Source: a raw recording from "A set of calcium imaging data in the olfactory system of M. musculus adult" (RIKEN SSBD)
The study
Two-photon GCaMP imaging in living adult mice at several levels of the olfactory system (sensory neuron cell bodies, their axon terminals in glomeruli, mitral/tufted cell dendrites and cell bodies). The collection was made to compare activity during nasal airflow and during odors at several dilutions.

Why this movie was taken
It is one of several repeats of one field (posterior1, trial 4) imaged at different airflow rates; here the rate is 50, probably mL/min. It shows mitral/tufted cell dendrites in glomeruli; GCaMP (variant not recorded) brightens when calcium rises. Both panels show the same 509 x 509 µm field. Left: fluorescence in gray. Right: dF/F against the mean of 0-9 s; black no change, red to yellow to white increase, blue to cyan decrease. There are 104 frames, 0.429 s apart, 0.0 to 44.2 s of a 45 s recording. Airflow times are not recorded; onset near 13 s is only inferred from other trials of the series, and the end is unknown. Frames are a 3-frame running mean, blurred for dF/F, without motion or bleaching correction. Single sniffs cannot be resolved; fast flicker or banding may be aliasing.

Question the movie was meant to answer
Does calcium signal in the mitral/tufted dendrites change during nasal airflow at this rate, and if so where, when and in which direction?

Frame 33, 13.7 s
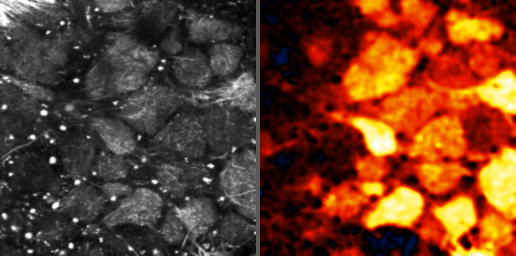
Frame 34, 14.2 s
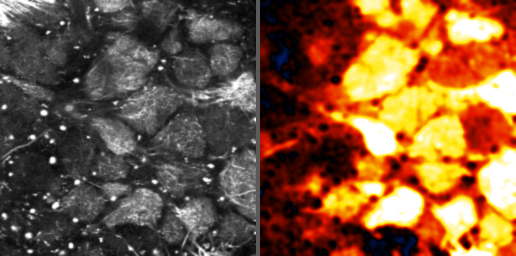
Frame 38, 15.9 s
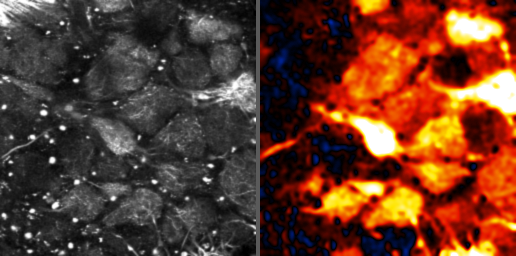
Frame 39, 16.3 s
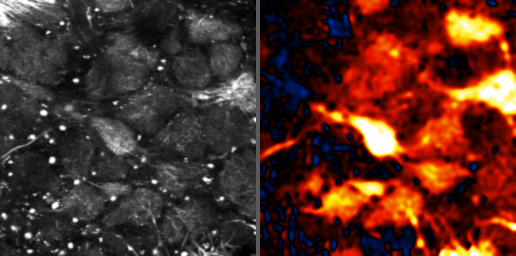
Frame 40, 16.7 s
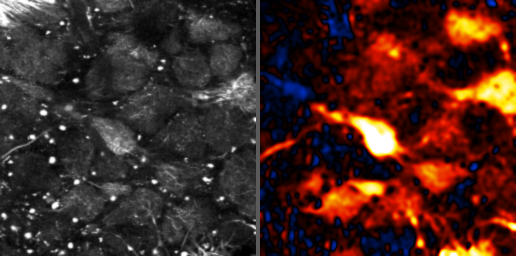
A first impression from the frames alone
One glomerulus goes through brief excitation, early cut-off, undershoot, then a rise lasting about 16 s. Seen: this tuft rises modestly at 13.7-14.2 s and is already darkening at 15.0 s, while the glomeruli around it are near peak. It is near rest at 15.9 s, 5-8% below rest from about 17 to 24 s, and evenly raised to its own border from about 26 to 42.5 s. Notes say the swing recurs in three repeats. Inference: its excitation is probably cut short and held down while airflow lasts, with a rebound or true OFF response afterwards. The late rise outlasts any plausible GCaMP decay and begins after most responses have ended. An airflow-OFF glomerulus would mean bulb output also encodes the end of flow. Alternatives: late odor contamination in the line, delayed retronasal or breathing changes, or a slow focus change that happens to favour this glomerulus.

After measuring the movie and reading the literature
One glomerulus brightens after nasal airflow apparently stops
In the smell-processing part of one mouse's brain, one small cluster of nerve-cell branches dims slightly while air is probably being blown through the nose and then glows about 13-25% brighter than at rest until recording ends, in six of six recordings of the same spot.

The tests that would settle the cause cannot be run here: flow duration never varies, there is no no-flow trial, and valve and breathing were not recorded. One prediction of the simplest mechanism also failed. If any suppressed glomerulus rebounds when flow ends, the other suppressed regions should rise too. At rate 50 only 1 of 10 did, the target itself; 8 of 10 stayed below rest.

What is seen is solid but narrow: one glomerulus, one animal, six of six trials. Most glomeruli in the field brighten strongly at about 13.3 s. This small one brightens briefly, sinks 4-9% below rest, then stands 13-25% above rest by 28-33 s. The rise is still there when recording ends. Its baseline wanders under 3%. Frames that share no raw data show the dip in every trial; the late rise clears every baseline frame in four trials but only in 9 of 12 and 7 of 12 late frames in the other two. Motion and focus do not explain it, and neither the running mean nor the display floor could create it.

The first reader's 'brief excitation' needs correcting. It is weakest at the centre, and nearby dark gaps gain comparable light. Depending on subtraction, 8-40% remains, so 'excitation cut short' is weakly supported.

Flow probably ended near 23 s: at rate 300, driven regions fall together from about 23.2 s, and the rate-100 trial agrees. The target's rise starts 2-4 s later. At higher rates more regions join: 5 of 7 suppressed regions rise over 5% at rate 100 and 7 of 9 at rate 300, one trial each. This favours an OFF-type response, which I put at 60%. Against it, the rate-300 rise is 1.7 s late without a later population fall, deeper dips do not give larger rises, and one region rises late with no dip.

Two rivals stay open: a fixed delay after onset, and the return of natural breathing or ambient odor, which can mimic offset responses.

Off-responses to odor are known in mitral cells (the nearest paper opened) and in juxtaglomerular cells, where duration was varied. What may be new is a long glomerulus-wide rise after airflow. The likely source paper could not be read and may already show it. I rate it a repeatable new case of a known kind, with the mechanism untested.

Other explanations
1. Fixed delay after onset: about 18%. For: start times nearly equal in 5 of 6 trials. Against: 300_4 starts 1.7 s later, and other regions rise near the same time only at higher rates. Duration never varies, so not excluded.
2. Return of natural breathing, ambient, retronasal or residual odor once flow ends: about 17%. For: lasts many seconds; more regions join at 100 and 300; a suppressed-only account fails for (175,170). Against: nearly confined to one glomerulus at rate 50, though a selective receptor could do that. No breathing trace. This would be tied to flow ending but not an OFF response of the circuit.
3. Focus, motion, bleaching: about 3%. Against: checks.
4. Slow carry-over between trials: about 2%. Against: flat baselines in 6 of 6.
5. Scattered light: explains some or most of the early peak, not the dip or late rise.
6. Display processing: the 3-frame running mean blurs by about 0.4 s and cannot make a dip or a rise lasting over 15 s; non-overlapping frames still show both. Subtracting a dark-vessel floor keeps both signs (dip -4 to -10%, rise +15 to +28%). A biased 0-9 s baseline would move dip and rise together and cannot create the 22-31% step between them. Percentages depend on detector offset; signs do not.

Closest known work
Nearest opened: PMC4219419: mitral cells occasionally show odor off-responses (citing Davison and Katz 2007; Kato 2012); none in almost 1000 external-tufted pairs. Left as new: airflow rather than odor, whole-glomerulus dendritic signal, and a rise of at least 15 s.
PMC3578271 (opened): OFF and inhibited juxtaglomerular cells, offset proven with three durations. Differs: interneuron somata, odor, and the duration test that is missing here.
PMC8059884 (opened): suppressed M/T calcium nearly always accompanies suppressed glutamate input; clean-air inhalation may lower glutamate. Differs: no long post-airflow rise in the passages read.
PMC3610170 (opened): sniff bursts at odor offset give apparent offset responses; supports the breathing rival.
PMC8127944 (opened): mentions rebound excitation of tufted cells after inhibition, citing Cavarretta 2018.
PMC3027679 (opened): airflow drives respiration-related M/T activity in rats; no lasting OFF state in passages read.
PMC11908152 (opened): excitation and suppression coexist among M/T glomeruli; odor.
Only passages around search words were read.

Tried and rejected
Motion, focus, bleaching, repeated frames: rejected. Scattered light: rejected for the late phase, accepted for part or most of the early peak. Running mean, display floor and baseline choice: rejected as cause. General rebound from suppression: came out against at rate 50, 1 of 10 regions. Rise scaling with dip: not found. Uniqueness: near-complete at 50, lost at 300.

